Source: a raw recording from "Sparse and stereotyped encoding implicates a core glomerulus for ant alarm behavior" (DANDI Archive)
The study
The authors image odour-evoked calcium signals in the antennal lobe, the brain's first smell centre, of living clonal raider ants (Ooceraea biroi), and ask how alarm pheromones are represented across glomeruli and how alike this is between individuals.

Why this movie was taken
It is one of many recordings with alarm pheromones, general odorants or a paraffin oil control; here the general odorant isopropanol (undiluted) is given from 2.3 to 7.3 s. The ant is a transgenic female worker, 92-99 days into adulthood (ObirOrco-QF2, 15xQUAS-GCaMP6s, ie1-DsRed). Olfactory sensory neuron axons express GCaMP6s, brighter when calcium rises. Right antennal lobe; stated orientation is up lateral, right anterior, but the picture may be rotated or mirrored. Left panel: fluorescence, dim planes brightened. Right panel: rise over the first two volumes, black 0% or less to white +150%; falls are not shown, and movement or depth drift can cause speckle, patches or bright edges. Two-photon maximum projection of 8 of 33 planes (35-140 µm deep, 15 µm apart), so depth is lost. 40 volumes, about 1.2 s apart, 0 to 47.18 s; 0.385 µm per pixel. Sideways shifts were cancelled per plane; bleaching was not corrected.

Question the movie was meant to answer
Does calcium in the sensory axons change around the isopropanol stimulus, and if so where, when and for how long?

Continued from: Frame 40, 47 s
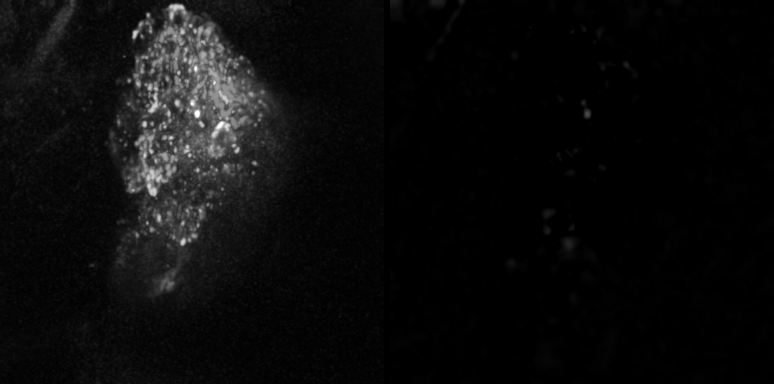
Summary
Olfactory sensory neurons carry odour information from the antenna to glomeruli, where firing opens terminal calcium channels and drives transmitter release. GCaMP6s reports that presynaptic calcium. At 0 s the labelled terminals sit at baseline. Isopropanol flows from 2.3 to 7.3 s, and by 4 s several patches rise. By 5 s an elongated, glomerulus-sized territory near the tapered end stands out, probably one receptor channel recruited by the odour. Its mean rise plateaus at 80 to 88% until 8.5 s, then falls steadily, to just under half by 16 s and about a sixth by 22 s. It rebounds briefly during a tissue shift at 23 to 24 s, shrinks to a faint spot by 39 to 41 s and is indistinguishable from background from 42 s. A round unit touching it and a patch at the near edge follow similar, smaller courses. Elsewhere, rims, haze and spots come and go between volumes while the labelled axons change shape, so the brain was probably shifting in depth. No rise suggests new odour input later, and the lobe ends mostly quiet at 47 s, about 15% dimmer than at the start.

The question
Probably yes, in a few places. A localised rise in sensory axons began within one to two seconds of isopropanol onset (4 to 5 s), in the elongated territory near the tapered end, with smaller parallel rises beside it and at the near edge. The axon image agrees: the territory's axons brighten by about 20% while those around them do not. The rise began to decline between 8.5 and 10 s, with a time constant of about 9 s, and its last trace outlasted the pulse by nearly 35 s. The frames at 11, 18, 27 and 47 s show it high, reduced, thin and gone. The axons never regained their pre-odour pattern, yet the territory still faded, so a lasting displacement is a poor explanation. Broader rises, including the cluster near the opposite tip at 11 s, were too unstable to count as responses. Movement began alongside the odour response, the baseline is only two volumes, and falls are hidden, so the exact duration is uncertain and inhibition cannot be judged. A localised answer fits earlier work: concentrated isopropanol often evoked very broad responses in young clonal raider ants but not in two-month-old ones (PMC11265976).

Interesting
1. The candidate channel outlasts a five-second pulse by tens of seconds. Undiluted odour may linger, or receptor neurons may keep firing; in flies, intense odour prolongs antennal firing and terminal calcium outlasts it (PMC4994068). A recording of 4-methyl-3-hexanol in this same ant also shows glomerulus-like territories fading over tens of seconds, so slow decay is not peculiar to this trial. Confidence that the decay is calcium is moderate; confidence in its cause is low. Antennal recordings with measured odour concentration, repeated at several dilutions and with paraffin oil, would separate these.

2. One unit appears as a ring (0 and 27 s) or an arch (11 and 47 s). It may be a single glomerulus with sensory axons concentrated in its rim, cut at different depths. That its shape tracks depth is fairly likely; that it is one glomerulus is less certain. A finely spaced stack with synaptic and projection-neuron labels would show where axons contact their partners.

3. One small punctum in the middle brightens over the last two volumes in both views, without odour. It could be spontaneous calcium in a terminal cluster, or an axon entering a sampled plane. Confidence is low. Fast imaging of that site against the calcium-independent DsRed, if these axons carry it, or another structural label, plus antennal removal, would test this.

